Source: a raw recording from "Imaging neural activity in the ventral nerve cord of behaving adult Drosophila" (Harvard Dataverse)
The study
The authors open the dorsal thorax of adult flies for two-photon imaging of the nerve cord and neck connective while the tethered animal moves its legs on a spherical treadmill.

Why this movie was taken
It is one of many whole trials collected to assess the functional properties of DNa01, a pair of descending neurons whose axons project to leg neuromeres. Nobody picked it for its content. Left: x-z cross-section of the neck connective; GCaMP6s cyan (calcium), tdTomato red (activity-independent), both white. Cyan rising relative to red reports calcium; changes or shifts shared by both suggest tissue motion, which is not corrected. Spots are not individually identified and may include other axons; the fly's left and right are unrecorded. 0.166 µm/px horizontally; depth scale unknown. Right: infrared side view, one snapshot per frame, with yellow tint on pixels that moved; black where video is missing (video covers 1.3-233.5 s). Steps and walking direction are not resolved. 350 frames, 0.669 s apart, each the smoothed mean of 2 scans. Air puffs at 30.6, 32.6, 34.5, 56.5, 58.9, 88.5, 215.7, 217.8, 219.8, 221.6, 223.5 and 231.9 s.

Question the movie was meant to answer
Does calcium in these axons change over the trial, and how, if at all, does it relate to the fly's movements?

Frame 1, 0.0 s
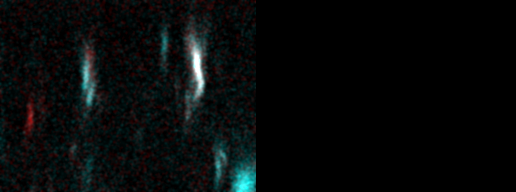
The neck connective carries the axons through which the fly's brain commands the leg circuits of the ventral nerve cord, and here it is cut optically across its cable. DNa01 is a descending pair, one axon per side, so a calcium rise in either would be a proxy for spikes travelling from brain to leg neuromeres. GCaMP6s brightens when those spikes admit calcium, with decay slow enough to blur individual spikes, while tdTomato reports how much axon lies in the plane. The trial asks whether GCaMP6s rises relative to tdTomato as the fly moves, spontaneously or after air puffs.

Two large axon profiles stand well apart and are probably the DNa01 pair, though their identity is unconfirmed; their depth-wise stretch probably owes much to coarse axial resolution. One carries strong GCaMP6s and tdTomato together, the other is dimmer with GCaMP6s predominating. Smaller profiles carry mostly one marker, suggesting uneven expression or other axons, and a diffuse GCaMP6s-channel glow deep at one edge could be other tissue or autofluorescence.

A single frame cannot separate resting calcium from expression level, so these differences do not yet mean activity. No puff has come, and behaviour is still unrecorded, so the fly's state is unknown.

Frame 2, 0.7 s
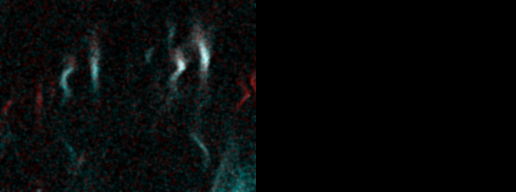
The neck connective is being displaced bodily, with no clear sign that its axons have changed their firing. Both large axons now appear twice, each pair separated sideways by a similar distance, about 4-5 µm. A smaller axon and the tdTomato-only profile on the opposite side seem to double in the same way. New axons cannot appear in under a second, so the likeliest reading is that the two averaged scans caught the same cable in two positions. The sharp bends in one copy of each suggest it was still moving as successive depths were scanned. A tdTomato-only profile has also been carried in at the edge.

The strong axon's copies are dimmer in both markers, as splitting its signal between two positions would produce, so this is not evidence of falling calcium. The force probably comes from the fly itself, through leg, neck or gut muscle contraction, but behaviour is still unrecorded. No puff has been given, so if the fly did move, it was unprompted by one.

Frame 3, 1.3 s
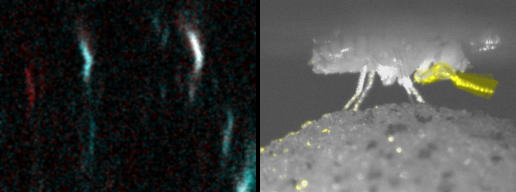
The connective has settled enough for each large axon to appear once again. Both lie between their earlier doubled positions, with their spacing across the cable almost unchanged. This supports bodily displacement of the whole cable at 0.7 s, not the appearance of new axons. The strong axon is brighter in both markers now that its signal is no longer split, so the recovery is not a calcium rise. The other axon still shows mostly GCaMP6s with little tdTomato, the same imbalance as at the start, so it may reflect expression or a standing calcium level.

Behaviour is now visible: one leg at one end of the body is held off the ball and sweeping, while the other visible legs stay mostly planted. With no puff yet, this is spontaneous, perhaps a reach or part of grooming. Leg muscle contraction could have tugged the connective earlier, but there is no video of that moment. Leg movement without a clear GCaMP6s rise over tdTomato gives no sign so far of linked firing.

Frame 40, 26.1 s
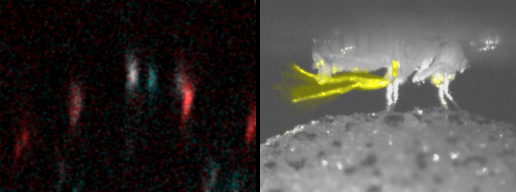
Calcium falls in both large axons, then returns briefly in the dimmer one when the fly appears to step. By 5.4 s both have shifted from strong GCaMP6s to mostly tdTomato. Shared motion should not reverse the marker ratio, and a small axon between them stays GCaMP6s-dominated, so the initial excess was at least partly raised calcium rather than expression. In another trial of this fly, begun during movement, both axons stayed high for the first 20 s, which argues against a scan-onset response; firing from unseen movement before recording is a likelier guess. Legs at the head end keep sweeping during the fall, probably in foreleg grooming, so such sweeping does not sustain the signal.

Widespread leg and ball motion at about 14-20 s suggests stepping. The dimmer axon's GCaMP6s recovers to match tdTomato at 16-18 s, then fades by about 21 s. The brighter axon gains only a little, and later, at about 19-22 s. A tdTomato-only axon gains none, so the dimmer axon probably fired more, and the pair, if that is what they are, responded unequally. Hindleg sweeping beside the body, probably grooming, follows on a nearly still ball with both axons low. Doubled profiles show continued connective movement, and the small central profile that brightens at 26.1 s does so in both markers, so it probably entered the plane. No puff has occurred.

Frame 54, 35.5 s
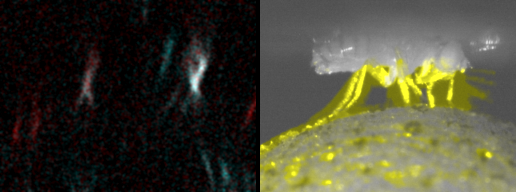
Calcium rises in the brighter large axon as the puffs rouse the fly from hindleg grooming into vigorous movement of all its visible legs. GCaMP6s is still weak against tdTomato there at 30.8 s, just after the first puff. It gains slightly by 32.1 s, and by 34.1 and 35.5 s it matches or exceeds tdTomato. Motion splits this profile at 35.5 s but should not shift the marker ratio, and the tdTomato-only axons stay unchanged, so increased firing is the likeliest cause. The other large axon shows at most a slight gain, so the pair, if that is what they are, may be unequally active.

A hindleg lowers at 30.8 s, both grooming legs are raised again at 32.1 s, and only then do the legs and ball move strongly, probably walking. The rise could reflect a descending walking command, arousal or a sensory response to air. The weaker stepping at about 14-20 s raised mainly the other axon, so stepping does not recruit the two in a fixed order or strength.

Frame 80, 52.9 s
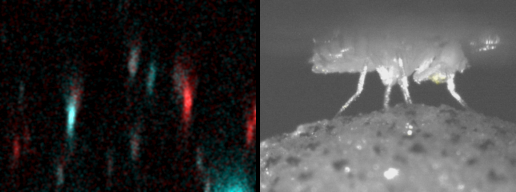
Calcium in the two large axons now parts ways, so they are not rising and falling as a matched pair. While the legs and ball move vigorously to about 45.5 s, probably in walking, the axon that lagged at 35.5 s becomes GCaMP6s-dominated by 38.1 s, so both are then elevated. The brighter axon dips from 44.2 s, partly recovers, then falls steadily from about 47 s and is mostly tdTomato by 50.2 s, while its partner keeps its excess to 52.9 s. Displacement of the whole connective, which still doubles and bends profiles at 41.5 s, would not push the two ratios in opposite directions.

The brighter axon's sustained fall fits the end of walking: by 46.8 s the ball is nearly still and only legs at the head end sweep, probably grooming. A single burst of all visible legs and the ball at 48.8 s does not halt the fall, so a short bout is not enough to restore it. By 52.9 s the fly stands almost motionless, yet the other axon stays high, longer than indicator decay alone readily explains. Sustained firing is likely, though a different axon entering the plane is possible. In electrical recordings DNa01 firing predicts low-gain turning [PMC12279373], but turning is unresolved here. No puff occurred after 34.5 s.

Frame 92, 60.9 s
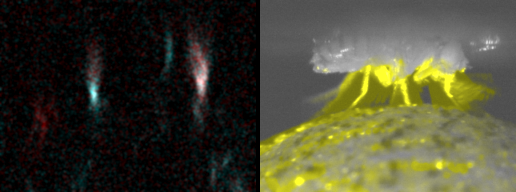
Puffs again raise calcium in the brighter large axon as the fly passes from standing to vigorous movement. The fly stands still through 55.5 s with this axon dominated by tdTomato, and just after the 56.5 s puff, at 56.9 s, the ratio is unchanged while the legs barely shift. GCaMP6s gains as legs and ball move at 58.2 s, then strengthens after the second puff until it nearly matches tdTomato at 60.9 s, when all visible legs and the ball move strongly, probably in walking. The connective shifts too, but the tdTomato-only axon gains no GCaMP6s, so increased firing is likely.

This repeats the rise after the first puffs, strengthening a link to puff-evoked movement, though arousal, air sensation and motor command remain inseparable. The other large axon keeps its GCaMP6s excess through the stillness, sagging only slightly before movement resumes, and shows no clear further rise by 60.9 s. Its elevated signal therefore does not require ongoing stepping, and the two axons remain differently active.

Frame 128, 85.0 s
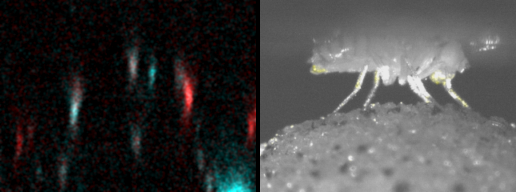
Calcium in the brighter large axon stays high through a long bout of vigorous movement, probably walking, then falls once the fly stops. GCaMP6s nearly matches tdTomato there from 62 to 78 s, even where motion doubles, bends or forks the profile. The legs and ball come to rest at about 78.5-79.6 s, and the ratio starts down then. A brief burst of all visible legs and the ball at 80.3-81.6 s does not stop the fall; the axon is mostly tdTomato by 81.0 s and remains so through the head-end leg sweeping that follows, probably foreleg grooming, and the standing at 85.0 s. With tdTomato still strong, loss of the axon from the plane cannot explain this, so firing probably dropped around the stop and was not restored by so short a burst.

The elevation outlasts the last puff by about 19 s, too long for a brief response to air alone. Together with the fall after the previous bout, this favours a locomotor command, feedback from the legs or arousal. The other large axon looks more mixed at 76-77 s but is GCaMP6s-rich again at 78-83 s and sinks only slowly as the fly stands, so it is not simply tracking the bout. The deep glow's return at 85.0 s is probably tissue re-entering the plane.

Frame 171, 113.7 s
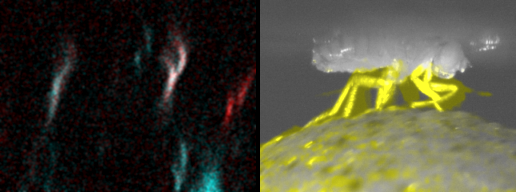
Calcium rises again during movement after a single puff, first in the dimmer large axon and only later in the brighter one. Before the puff the fly stands and the dimmer axon has sunk toward balance. At 89.7 s, about a second after the puff, both ratios are still low and only slight leg movement has begun. The legs and ball first move strongly at 90.3 s, and by 91-93 s the dimmer axon is clearly GCaMP6s-rich. The brighter one is still mostly tdTomato at 94.3 s, when all visible legs and the ball move vigorously, probably in walking, and reaches a near match only at 99.0 s, staying fairly close through 113.7 s. The two axons share the displacement of the connective, so motion would not separate them in time.

The brighter axon's build-up, sustained 25 s after the puff, fits drive linked to locomotion or arousal better than a brief air response. At 109.1 s the ball has slowed without a clear fall, so calcium does not follow momentary speed. The dimmer axon peaks at about 106-110 s, then slides toward balance by 113.7 s over several frames while its partner holds level. That slide begins before the profiles slant together in the last frame, so a real, axon-specific dip is likely; unequal drive during turning is one guess.

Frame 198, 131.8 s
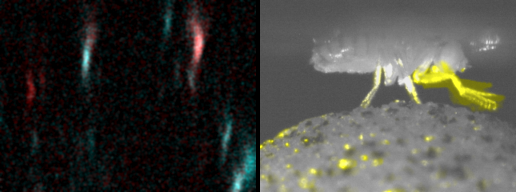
Calcium in the brighter large axon falls as this long movement bout ends, as it did after the two puff-linked bouts before. The legs and ball keep moving vigorously, probably in walking, to 128.5 s, 40 s after the puff, and there the axon's GCaMP6s nearly matches tdTomato. By 131.8 s the ball is almost still, only legs at one end sweep, probably in grooming, and the axon is mostly tdTomato. Its tdTomato stays strong, so firing probably dropped; a fall within about 3 s is plausible for indicator decay. The repeat strengthens the link to locomotor state over leg movement in general.

Within the bout the ratio also sags toward tdTomato by 123.1 s and recovers by 128.5 s while stepping apparently continues. This may be graded drive, perhaps related to unresolved turning or speed, though motion splits the profile at the dip.

The other axon stays near balance to about 115.7 s, is GCaMP6s-rich again by 116.4 s and mostly stays so through the stop, so its earlier dip was transient and was not shared by its partner. It holds through the brighter axon's sag at 123.1 s and again outlasts the bout.

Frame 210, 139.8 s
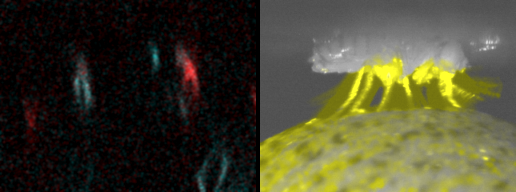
Calcium in the other large axon, which had outlasted the bout, now falls as the fly settles and rises again when movement resumes. It loses its GCaMP6s excess by 133.1 s as the sweeping leg is lowered, then becomes mostly tdTomato from 135.8 to 138.5 s while the fly stands nearly still. All visible legs and the ball start moving vigorously at 139.2 s, probably in walking, and by 139.8 s GCaMP6s again predominates in much of this axon. Movement splits its profile, but the small GCaMP6s-rich axon keeps its balance throughout, so a real calcium change is likely.

This axon may therefore share the bouts' drive but switch off later. The brighter axon sinks further into tdTomato during standing and has not recovered by 139.8 s; less than a second into movement that shows only that the other axon rises first, as it did after the puff at 88.5 s.

No puff has come since 88.5 s, so air is not needed for the other axon's rise. At 137.2 s the connective doubles while the legs stand, and in the same frame the mouthparts beneath the head move, so proboscis or associated neck and gut muscle could be what tugs it.

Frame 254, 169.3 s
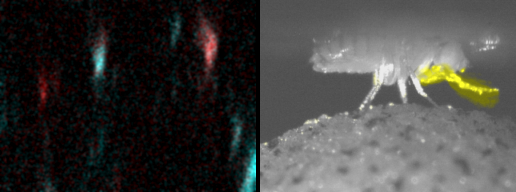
Calcium in the brighter large axon rises through a movement bout that no puff started, then falls once the bout ends. The last puff was at 88.5 s, so air sensation is not needed for this rise, and locomotor drive, leg feedback or internal arousal become the better explanations. The build-up is faster than after that puff: GCaMP6s is still weak at 139.8 s with the legs just moving, has gained much of its range by about 142 s, and nearly matches or exceeds tdTomato from 145 to 165 s. It stays high through a momentary halt of the ball at 149.2 s and at 159.2 s, when the legs and ball move much less, so it does not track momentary speed.

The ball stops at 167.9 s. By 169.3 s only legs at one end sweep, probably in grooming, and tdTomato predominates again. The small GCaMP6s-rich axon keeps its balance despite a large sideways displacement of the connective, so firing probably dropped. In electrical recordings DNa01 is hyperpolarised when a walking fly briefly stops [PMC12279373], which would fit this fall if the identity holds. The other large axon stays GCaMP6s-rich into grooming, supporting the idea that it switches off later.

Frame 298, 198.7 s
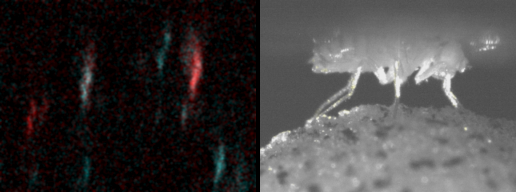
Calcium in both large axons stays low while the fly mostly stands, then rises in a short run of movement bursts that no puff started. By 174.0 s the grooming leg is down and the other axon has lost its GCaMP6s excess, again switching off only once the fly settles. A lone burst of all visible legs and the ball at 180.0-180.6 s resets the stance and is followed by only a small gain in both axons, which then stay weak against tdTomato to 188.7 s.

Stepping resumes at 189.3 s and is vigorous at 191.3-192.7 s, probably in walking. The other axon gains at the start; the brighter one climbs and nearly matches tdTomato in its core at 193-194 s, when the legs have already paused and then only hindlegs sweep. The tdTomato-only axon gains none, so firing probably increased in both, with calcium lagging the movement. The brighter axon declines through a further burst at 195.3-196.0 s and is mostly tdTomato when the fly stands at 198.7 s; the other has only partly declined. This supports a shared locomotor or arousal drive that short bursts recruit weakly.

The connective keeps shifting in depth and doubling during standing. Many of these shifts, as at 176.6, 183.3, 186.0 and 188.7 s, coincide with small movements of the mouthparts while the legs stand, so proboscis movement, or the neck and gut muscle working with it, probably moves it.

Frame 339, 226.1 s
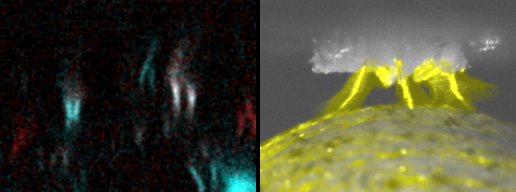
Calcium in both large axons rises and falls with one unprompted bout, then climbs again as the final puffs rouse the fly. Vigorous leg and ball movement begins at 202.0 s; at 203.4 s tdTomato still predominates in the brighter axon and GCaMP6s is weak in its partner. Both climb within the bout, reaching near-matched or higher GCaMP6s at 204.7-206 s, about 3 s after onset. The partner is already falling by 208.1 s, when the ball is still and only legs at the head end sweep, and it is mostly tdTomato at 210 s while the brighter axon still holds some of its gain; both are low as the fly stands at 212.8 s. Here the brighter axon is the slower to switch off, so the partner's late shut-off is not a fixed property of its indicator or calcium clearance.

After the 215.7 s puff, movement begins with both ratios still low. By 221.5 s GCaMP6s nearly matches tdTomato in the brighter axon only; by 226.1 s, during vigorous probable walking, it also strongly dominates its partner. The tdTomato-only profiles gain none, so firing probably increased despite doubling of the profiles. The partner lags here but led at 139.8 s, suggesting shared arousal or locomotor drive with additional axon-specific input.

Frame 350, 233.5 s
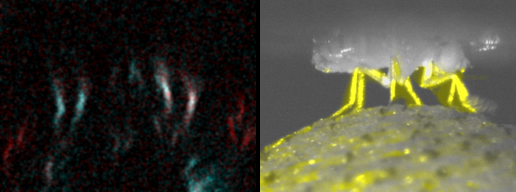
Calcium in the brighter large axon dips as the fly pauses, then begins to recover after the last puff. Its GCaMP6s matches or exceeds tdTomato at 227.5 s while the legs still swing, declines as movement subsides, and falls below tdTomato by 230.8 s, when the fly stands nearly still. At 232.2 s, just after the 231.9 s puff, all visible legs and the ball move strongly with the ratio still low; by 233.5 s GCaMP6s nearly matches tdTomato again. Indicator lag alone could put movement first, so this order does not show that the axon follows movement.

The other axon declines over the same pause, from its peak at 228.8 s, but keeps a GCaMP6s excess, and it too turns up slightly by 233.5 s. The two therefore dip together here; the pause is too short to show which would switch off later.

Across the trial, calcium in both axons does change, usually rising around vigorous movement, with or without puffs, and falling at rest. This favours locomotor or arousal drive with axon-specific timing. Steering, leg feedback and motor command remain unseparated, and DNa01 identity is unconfirmed.

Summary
Descending axons in the neck connective carry commands from the brain to the leg circuits, and spikes admit calcium that brightens GCaMP6s relative to tdTomato. Two large axons, probably the DNa01 pair, started GCaMP6s-rich and declined by 5.4 s, perhaps after unseen movement. Apparent stepping at about 14-20 s brought a transient rise in the dimmer axon (16-18 s) and little in the brighter. After the first puffs, calcium rose in the brighter axon by 34-35 s and in its partner by 38 s. The brighter axon then rose in successive vigorous bouts, probably walking (about 58-78, 90-131, 139-167, 189-196, 202-207 and 216-230 s), and fell as each ended, including during grooming at 169.3 s. Its partner often stayed high through grooming or standing, as at 52.9 and 85.0 s, but fell during quiet periods by 135.8 and 174.0 s, and fell faster than the brighter axon at 208-210 s. Bouts after 139 s and near 191 and 202 s began without puffs. Throughout, the connective shifted and doubled its profiles, even while the legs stood.

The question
The movie answers largely yes, with the cause open. Calcium does change: the brighter axon moves from nearly matched markers at 35.5 s to tdTomato dominance at 85.0 and 169.3 s, then back toward a match at 233.5 s. Because tdTomato-only axons gain no GCaMP6s, motion alone is an unlikely cause. Both axons' GCaMP6s share follows ball movement best after a lag of about 1.3 s (correlation about 0.74 for the brighter, 0.62 for the partner), and both also follow movement in another trial of this fly without puffs, so air is not required. Leg sweeping alone, as at 169.3 s, does not sustain the brighter axon, and short bursts at 48.8, 81 and 195 s do not halt its fall. The partner is more loosely related, being GCaMP6s-rich at 85.0 s while the fly stands. In other work most recorded descending axons encode walking [PMC9605690], and DNa01 predicts turning and is hyperpolarised at brief stops [PMC12279373]. Slow indicator kinetics, sparse sampling, unresolved turning and uncorrected motion leave cause, steering and axon identity unresolved.

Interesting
The two axons change order. The partner rose first at 16, 91 and 139 s, the brighter axon first after the puffs at 30.6-34.5 and 215.7 s. The partner usually fell later, but at 208-210 s it fell first. This could reflect turning in different directions on top of a shared locomotor drive, or lateralised air input. I am fairly sure of the order, less of the cause. Faster imaging with ball rotation tracked, and puffs from each side, would separate these.

The brighter axon's build-up varies: several seconds into movement it was still low at 94.3 s, yet it took about 3 s after 139.2 and 202.0 s. It may reflect accumulating arousal, leg feedback, turning or gradual recruitment rather than a start command. I am moderately sure, given motion and indicator lag. Faster motion-corrected imaging, with and without leg sensory silencing, or brief silencing of the axon at bout onset, would test this.

The connective shifts in depth while the legs stand still, often just as the mouthparts move (176.6, 183.3, 186.0, 188.7 s). Proboscis movement, or swallowing and neck muscle working with it, may pull it. I am fairly sure of the coincidence but not the mechanism; imaging gut and neck muscle alongside the connective, or immobilising the proboscis, could identify it.

